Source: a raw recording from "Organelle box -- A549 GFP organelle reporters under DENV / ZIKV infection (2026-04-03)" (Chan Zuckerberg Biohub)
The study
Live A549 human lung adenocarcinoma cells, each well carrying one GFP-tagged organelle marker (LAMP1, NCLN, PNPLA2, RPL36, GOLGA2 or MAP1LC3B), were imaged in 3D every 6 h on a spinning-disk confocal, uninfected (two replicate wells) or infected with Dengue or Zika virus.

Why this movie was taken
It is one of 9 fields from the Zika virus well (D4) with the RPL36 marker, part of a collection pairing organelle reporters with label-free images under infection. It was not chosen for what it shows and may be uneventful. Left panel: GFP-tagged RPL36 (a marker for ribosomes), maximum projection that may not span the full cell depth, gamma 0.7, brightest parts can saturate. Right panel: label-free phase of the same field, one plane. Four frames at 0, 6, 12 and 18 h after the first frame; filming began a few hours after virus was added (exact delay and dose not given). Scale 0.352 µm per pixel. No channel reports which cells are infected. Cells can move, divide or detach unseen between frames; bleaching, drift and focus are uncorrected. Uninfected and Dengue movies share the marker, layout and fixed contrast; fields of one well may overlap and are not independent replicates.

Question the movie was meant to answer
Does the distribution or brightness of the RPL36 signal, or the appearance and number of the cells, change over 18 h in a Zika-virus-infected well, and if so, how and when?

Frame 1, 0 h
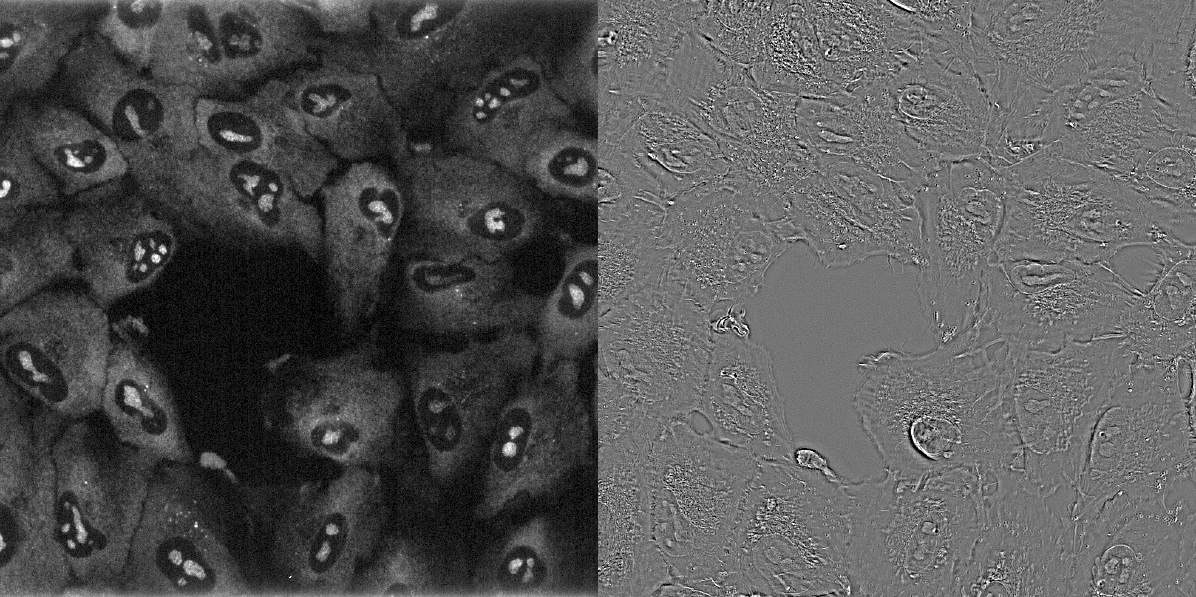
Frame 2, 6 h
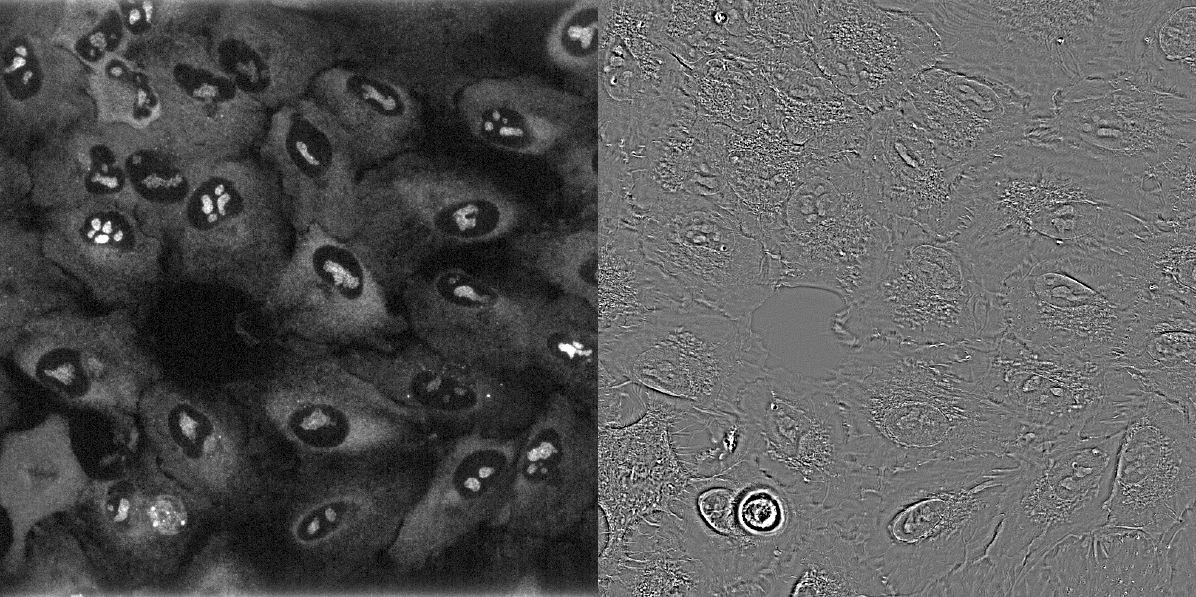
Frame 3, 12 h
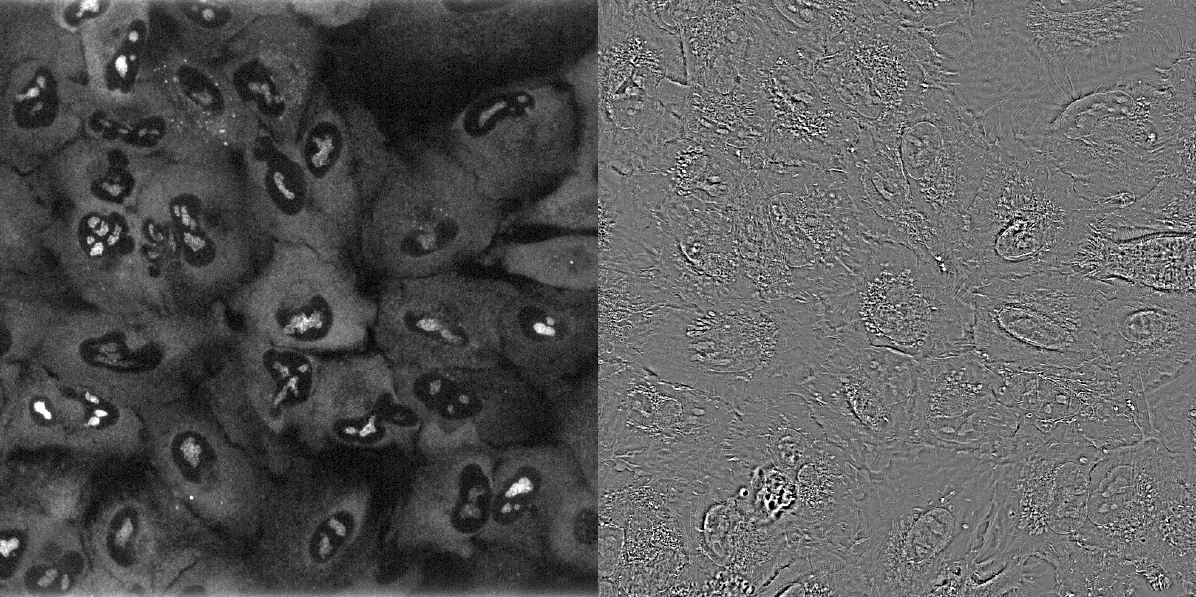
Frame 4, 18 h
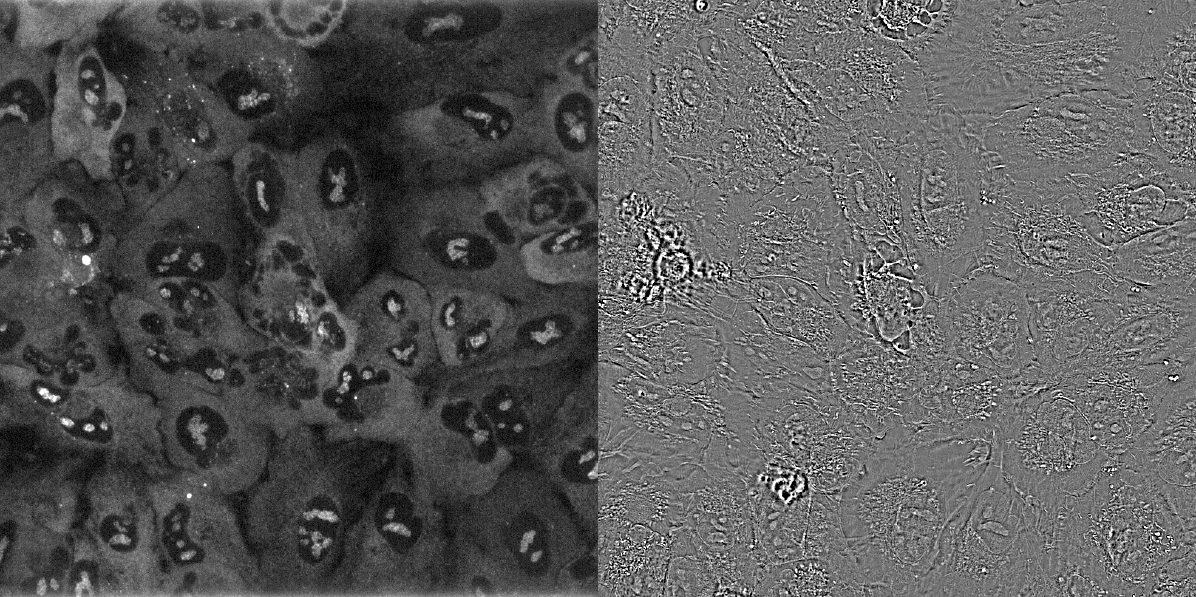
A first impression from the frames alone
Nuclei become rings or clusters of small lobes around ribosome-bearing cytoplasm between 12 and 18 h. Seen: at 12 h most distorted nuclei are notched or bent, with one cluster of small pieces. By 18 h at least five cells contain rings or clusters of small RPL36-poor lobes, some with nucleoli. Known: in astrocytoma cells Zika condenses ER beside a bean-shaped nucleus at 12-24 h (PMC8699624), and it raises the share of multipolar spindles in HeLa cells (PMC5303270). Inference: ER pressure on an intact interphase nucleus, or micronucleation after faulty mitosis. The abrupt onset in several cells is what makes this worth following, but infection is unmarked and uninfected fields also contain lobed nuclei.

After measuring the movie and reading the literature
Some 'ring nuclei' look like vacuoles instead
In one field of a Zika-treated well, about eight cells hold rings or clusters of small dark pockets at 18 hours; label-free images suggest that in three of them the pockets are fluid-filled bubbles beside a nucleus, while in the other five the nucleus itself looks lobed, and whether the virus caused either is untested.

No test here can show infection, DNA or ER, so cause is untested. What is seen: at 18 h about eight cells of one Zika-well field hold rings or clusters of ribosome-poor lobes; at 12 h there is one such cluster, and few earlier. Eye counts were not blind.

RPL36 is a negative stain: anything without ribosomes is dark. The phase panel divides the eight. In 3 of 8, including the striking central ring, the lobes match smooth, clear, hard-rimmed pockets without nucleoli, with a nucleolus-bearing nucleus beside them in 2 of 3. I read these as vacuoles. The measurement supports 2 of 3: median phase-edge SD is 49.7 and 50.0, but 41.3 in the third, within the 31.4-43.7 of the lobed regions. In 5 of 8 the nucleus itself looks lobed or fragmented, mostly with nucleoli in lobes.

The evidence for a field-level change is mixed. Clusters of four or more dark objects rise 2, 2, 5, 9, against 0-4 in five other fields at 18 h, and rimmed objects rise 1 to 23 against 2-13. Against it: per detected nucleus, small dark objects do not rise (3.2 to 3.4) and two other fields exceed the main one; DENV3 at 6 h equals it in clusters per nucleus (0.35 against 0.36); DENV3 has more objects with very strong phase edges (14 against 12); and solidity does not differ. The strong form recurs in 0 of 5 other movies. One cell in ZIKV_3 is similar, none in ZIKV_8; one uninfected field has a rimmed pocket that I took for a gap.

Projection matters. A maximum projection can overlay two cells' nuclei, or lay ribosome-bearing cytoplasm over one nucleus and make it look split, so some of the five lobed cells may be exaggerated; phase, one plane, cannot exclude this. It cannot make the pockets seen independently in phase. No averaging was applied; four frames 6 h apart hide whether onset is abrupt and whether cells divided.

Nearest opened paper: Zika-infected myoblasts with strong vacuolisation and nuclear alterations; a review describes ER-derived vacuoles, and a bean-shaped nucleus beside the viroplasm is published. Bodies cupped by two lobed nuclei here are not clearly distinct in brightness, and a control has a similar patch.

Conclusion: the dark lobes are real but probably of two kinds, so 'nuclei become rings' is too broad. What remains new is small: in three cells of one field, probable vacuoles pass for nuclear fragments in a ribosome image. Their viral origin is plausible, not shown.

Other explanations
(a) All eight cells' lobes are nuclear: for, GFP darkness alone does not distinguish (0.52-0.57 against mostly 0.51-0.56) and one ring cell's phase edges are in the lobed range; against, clear rimmed pockets in 3 of 8. About 15%.
(b) The pockets are gaps between or under cells rather than vacuoles: for, some lie at cell edges and uninfected1_8 has a similar pocket; against, they ring the cell interior in the central and top cells. About 10-15%.
(c) Lobed class from failed mitosis or slippage: for, separate nucleolus-bearing lobes and multinucleate cells; no division was followed, as frames are 6 h apart. About 30%, untested.
(d) Lobed class as ordinary A549 variation in a crowded field: for, lobing in uninfected cells, equal solidity, no rise of small objects per nucleus, DENV3 at 6 h equal in clusters per nucleus; against, clusters 2 to 9. About 40%.
(e) Vacuoles from non-viral stress (dying neighbours, crowding, light): about 45%; debris is nearby and ZIKV_8 lacks them.
(f) Projection: see full report; could create some apparent lobes, not the pockets seen in phase.
Causes of the lobed class may combine.

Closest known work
Nearest opened: PMC7508361 (passages): Zika-infected human myoblasts at 48 h show strong vacuolisation and nuclear alterations by EM, called paraptosis-like. Same: vacuoles and altered nuclei in one culture; differs: confirmed infection, other cell type, later, EM.
PMC6971992 (review, passages opened): ER-derived vacuoles by time-lapse and EM, citing Monel 2017. The primary paper PMC5470047 was not readable.
PMC8699624 (passages opened): toroidal viroplasm beside a bean-shaped nucleus by 24 h; the few mitoses seen were normal. Resembles the notched class; no multi-lobe clusters in the passages read.
PMC10754076 (passages opened): ER gathers into perinuclear replication compartments; no lobed nuclei in the passages read.
PMC5303270 (passages opened): supernumerary centriolar foci and multipolar spindles in infected HeLa; relevant to rival (c), not A549.
PMC9431523 (passages opened): impedance kinetics of Zika cytopathic effect in A549; no vacuoles in the passages returned.
PMC9555206, PMC7697661 (not opened, abstracts): vacuoles in Zika-infected neural progenitors. PMC5180086 (not opened): mitosis abnormalities in neural progenitors.
Left as new: only that such pockets mimic nuclear fragments in a ribosome-marker image of A549 cells, in 3 cells of one field.

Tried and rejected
First segmentation's nucleolus test failed on obvious nuclei; the revised one misses many nucleoli and outlines gaps. Phase-rim thresholds do not isolate vacuoles: DENV3 and uninfected1_8 also score, and DENV3 exceeds the main field above 50. Normalising to detected nuclei removed the rise in small dark objects. Solidity did not separate conditions. Body brightness inconclusive. Blind scoring was not achieved: I recognised the shuffled tiles. Cells were not tracked; the match of the central cell from 12 to 18 h is by position and brightness only. Drift estimate uninformative.

